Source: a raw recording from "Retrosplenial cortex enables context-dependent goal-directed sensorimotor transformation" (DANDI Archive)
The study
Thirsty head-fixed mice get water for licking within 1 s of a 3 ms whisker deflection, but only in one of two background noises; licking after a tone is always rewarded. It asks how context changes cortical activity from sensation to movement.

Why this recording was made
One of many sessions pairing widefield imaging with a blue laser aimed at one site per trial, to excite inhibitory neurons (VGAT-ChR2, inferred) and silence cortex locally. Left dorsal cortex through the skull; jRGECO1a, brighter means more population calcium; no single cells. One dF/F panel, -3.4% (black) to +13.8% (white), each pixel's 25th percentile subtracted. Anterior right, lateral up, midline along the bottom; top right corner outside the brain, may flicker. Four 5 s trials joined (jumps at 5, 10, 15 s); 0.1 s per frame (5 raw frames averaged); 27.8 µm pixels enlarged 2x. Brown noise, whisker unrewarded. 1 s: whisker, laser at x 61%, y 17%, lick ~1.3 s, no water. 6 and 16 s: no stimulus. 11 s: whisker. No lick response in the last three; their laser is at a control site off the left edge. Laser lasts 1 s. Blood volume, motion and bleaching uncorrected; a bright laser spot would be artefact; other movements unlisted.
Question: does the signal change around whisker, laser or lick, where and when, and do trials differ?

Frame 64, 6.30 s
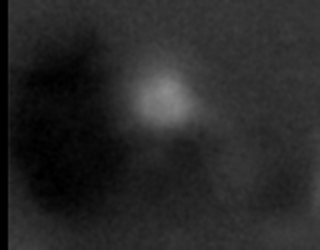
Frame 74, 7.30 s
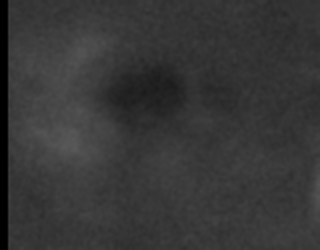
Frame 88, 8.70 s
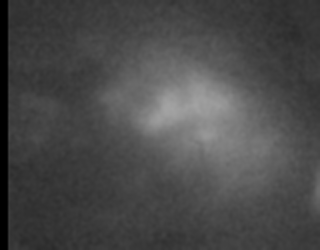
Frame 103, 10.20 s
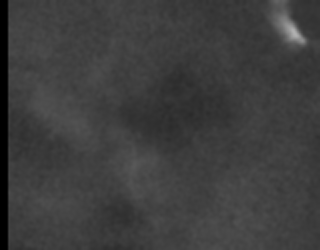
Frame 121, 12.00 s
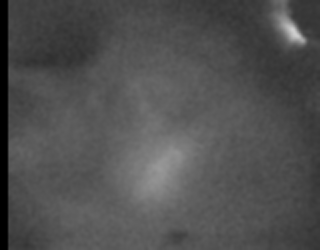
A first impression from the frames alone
The control-site light is probably not neutral for posterior cortex. Seen: posterior cortex falls around light onset in all three control-site trials and has recovered at or shortly after offset, although most of it recovers mid-light in the third trial, leaving a posterior-lateral remnant to about 12.0 s. Inference: stray light recruits VGAT interneurons. The early recovery could mean rising drive overcomes weak inhibition, since the central-medial activation begins as the low contracts. If the whisker areas are partly included, the light could also contribute to the weak S1 response in trial three.

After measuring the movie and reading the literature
Off-brain control laser may quiet posterior cortex
When the laser was parked just off the brain as a supposedly harmless control, the calcium signal at the back of the mouse cortex was unusually low during the light in 7 of 8 trials from three mice and rose within a few tenths of a second of light-off in all 8, possibly because some light still reached inhibitory neurons, which was not tested.

The cause could not be tested: no opsin-negative jRGECO1a mouse, light-off trial or shielded beam is among the movies. What can be tested is whether the fall is there, and it is.

In this experiment the laser is aimed off the brain in half of trials, as the no-silencing reference. In the main movie, posterior signal under that light lies 3.1, 3.1 and 4.4 points of dF/F below its surroundings in time; with the laser 61% across it lies 1.4 above. Over all 8 control-site trials in 3 mice it is negative in 8, beyond the 5th percentile of light-free windows in 7, and beyond their minimum in 6. At light-off it steps up beyond the 95th percentile in 8 of 8, or in 6 of 8 relative to frontal cortex. The average patch is deepest 11% in from the left and half as deep about 2.8 mm into the field.

Several measurements limit this. In main trials 3 and 4 the fall starts in the 0.1 s bin before the light and covers most of the cortex, so the first step is probably spontaneous. Trial 3's size is inflated by its later rise, and in trial 2 the fall is largely shared with frontal cortex. Two whisker/lick trials show little or no early fall. Four of 8 on-brain laser trials also give a large light-off step. Trial 3's early recovery and lateral remnant are real, but their explanation rests on one trial.

My best explanation, about 65%, is unintended silencing: stray light excites inhibitory neurons and lost excitation spreads. Three distant laser sites spare the back and three nearer ones lower it, but a fourth near site (27,17) does not, and distance is not a significant predictor. Light tails and wider suppression are known in VGAT-ChR2 mice (PMC6892606), although the reach here is longer. The main rival is that the mouse sees the flashes; the known retinal effect is an increase (PMC11543908), and eye exposure is unknown. The tdTomato mouse shows only slow falls, mostly after lick trials, but was not tested at the control site. Averaging to 0.1 s blurs timing and clipping shrinks depth; neither would make a one-second fall.

The paper calls these trials non-stimulated and uses them as reference; I found no passage reporting activity caused by the control beam. Spread of photoinhibition is known. What is left is that the reference condition may carry it. Whether it reaches whisker cortex or biases behaviour is inference.

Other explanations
1. Mouse sees the flashing light and visual cortex is modulated (about 17%). For: location; visible 50 Hz light; my search terms found no masking light in the paper; site dependence is not significant. Against: no onset rise in the catch trials; retina-driven laser responses in opsin-free mice were mean increases (PMC11543908); distant lasers spare the back in 3 trials. Eye exposure by site is unknown.
2. Haemodynamic, motion or optical artefact (about 8%). For: no correction. Against: rise within about 0.3 s of light-off; blue light on jRGECO1a brightens (paper); tdTomato mouse shows only slow falls, mostly after lick trials, but has no control-site trial and differs in indicator.
3. Spontaneous fluctuation (about 5%). For: pre-light dips in main trials 3 and 4; light-free falls as deep as -2.87. Against: 7/8 beyond the sham 5th percentile and 8/8 light-off steps beyond the 95th.
4. Light-evoked change of movement or arousal (about 5%). For: other movements not listed; trial 2's fall is shared with frontal cortex. Against: frontal S varies from -1.57 to +3.29 across the 8 trials while posterior S is always negative.

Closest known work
Nearest: PMC6892606 (opened, passages). Same: VGAT-ChR2 silencing spreads beyond the light; light tails act over 1 mm away; pyramidal suppression about 1 mm further; rebound. Differs: on-cortex spots, spikes. Left as new: a low posterior calcium signal under the off-brain reference beam itself, in 7/8 trials.
PMC13313688 (opened): same data; beam off the brain treated as non-stimulating.
PMC11543908 (opened, passages): laser without opsin activates contralateral visual cortex via the retina. Same: unintended effect of light. Differs: mean increase, no opsin.
PMC8457825 (opened, passages): off-target network effects of silencing in monkey V1; different species, opsin and control.
PMC8324299 (opened): silencing map with widefield imaging; no off-brain control passage found.
PMC4686123 (abstract only): retinal artefact of brain light on behaviour.

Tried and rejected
Spontaneous dips as the whole cause. Distance-graded effect of laser site: suggested, not significant, 27,17 against, so not claimed. Display clipping, 25th-percentile subtraction, 0.8 px smoothing and trial joining as sources: windows lie within single trials, the subtraction is constant, clipping shrinks the fall; averaging 5 raw frames limits timing to 0.1 s and could blur onset by one bin, not create a 1 s fall. Excerpting: 8 control trials are a small chosen sample. Bright laser spot at the left edge: none seen. Light contributing to weak S1 in trial three: cannot be separated. Flicker under light as a 5 Hz rhythm: at the sampling limit and present without light, so not claimed.

